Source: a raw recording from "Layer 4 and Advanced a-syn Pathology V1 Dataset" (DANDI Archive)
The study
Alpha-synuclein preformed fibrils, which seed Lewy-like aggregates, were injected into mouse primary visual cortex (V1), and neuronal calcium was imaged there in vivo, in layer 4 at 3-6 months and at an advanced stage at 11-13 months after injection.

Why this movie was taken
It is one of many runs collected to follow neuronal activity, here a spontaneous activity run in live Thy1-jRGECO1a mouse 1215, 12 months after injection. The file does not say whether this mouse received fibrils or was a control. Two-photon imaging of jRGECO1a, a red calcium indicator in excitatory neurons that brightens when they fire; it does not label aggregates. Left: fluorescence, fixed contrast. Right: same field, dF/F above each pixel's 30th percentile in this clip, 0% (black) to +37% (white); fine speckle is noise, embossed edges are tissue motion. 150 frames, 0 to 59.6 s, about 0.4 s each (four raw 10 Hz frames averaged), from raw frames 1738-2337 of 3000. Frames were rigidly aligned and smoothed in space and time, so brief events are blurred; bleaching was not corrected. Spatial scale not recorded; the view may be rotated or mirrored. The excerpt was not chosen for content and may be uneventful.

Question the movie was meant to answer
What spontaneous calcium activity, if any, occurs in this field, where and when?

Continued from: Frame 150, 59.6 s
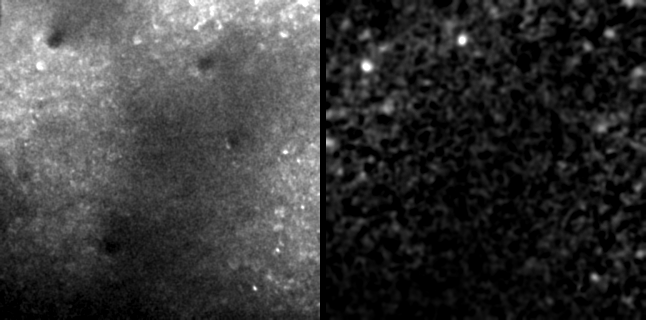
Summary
Cortical excitatory neurons report spiking through jRGECO1a: calcium enters, the indicator brightens, and the signal fades as calcium is cleared. Without a stimulus, recurrent circuits, thalamic input and arousal can all drive this firing. Here activity was mostly sparse, and a limited set of cells probably took turns bursting. An upper-right pair was active in the first seconds, and scattered sites followed until about 20 s. Two broader phases, strongest on the left, stood out: at 20.8-22.0 s and at 54.8-55.6 s some 15 to 20 sites were active at once. Both began as the tissue recovered from a brief movement, at 20.4 and 53.6-54.0 s. Between them a lower-right cell burst strongly at 24.4-25.2 s, and the cell below the upper-left vessel fired at 33.6, 36.4 and 45.2 s, then stayed active from 47.6 to 52.8 s and returned at 59.6 s. The upper-right pair fired again in overlapping succession at 55.2-58.8 s. Diffuse signal swung repeatedly by about 5 to 10% while fine grains kept their contrast. Shared neuropil activity, or a field-wide change in light, explains most of these swings better than axial motion.

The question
The movie answers this partly. Spontaneous calcium activity does occur: local, brief and mostly asynchronous, concentrated at left and upper left, upper right and lower right, with few convincing events in the dim centre. The best evidence is the lower-right burst near 24.8 s, the sustained cell at 47.6-52.8 s and the upper-right bursts at 55.2-58.8 s, which had compact raw profiles and rose independently of the background. The multi-site phase at 20.8-22.0 s is probable but mixed with motion; the one at 55.2 s is cleaner, because the tissue had settled. At 14.0 s almost no strong site is visible. No field-wide volley of cells was clear. Weak events and diffuse swings remain uncertain, and nothing here links activity to alpha-synuclein.

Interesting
1. A few cells do much of the firing. The spot below the upper-left vessel is active at 20.0, 33.6, 36.4, 45.2, 47.6-52.8 and 59.6 s. The upper-right pair is active at 0-2 s, weakly near 7 and 22 s, and strongly at 55-59 s, and the lower-right spot at 3.6 and 24.8 s. Unusually excitable or well-connected cells could explain this. I am confident of the positions, less sure each is one cell. Motion-corrected traces from the whole run, with volumetric imaging, would test it.

2. Both collective phases came with or just after tissue movement. A shift in arousal or locomotion could drive both, since many V1 principal cells are more active during running [PMC7318612], or motion could mimic recruitment. At 55.2 s the tissue had settled, which favours real activity, but two episodes are few. Pupil and running records, with a calcium-insensitive reference fluorophore, would separate these.

3. Some bright right-side grains keep steady fluorescence, including at 14.0 and 45.2 s, without lasting dF/F peaks. Indicator trapped in lysosomes is a strong candidate, because jRGECO1a accumulates there in these mouse lines [PMC6181368] and responds poorly to calcium [PMC4846379]. Lipofuscin, silent neurites or cells with chronically high calcium are alternatives. Emission spectra, then lysosomal staining of the same field, could distinguish them.

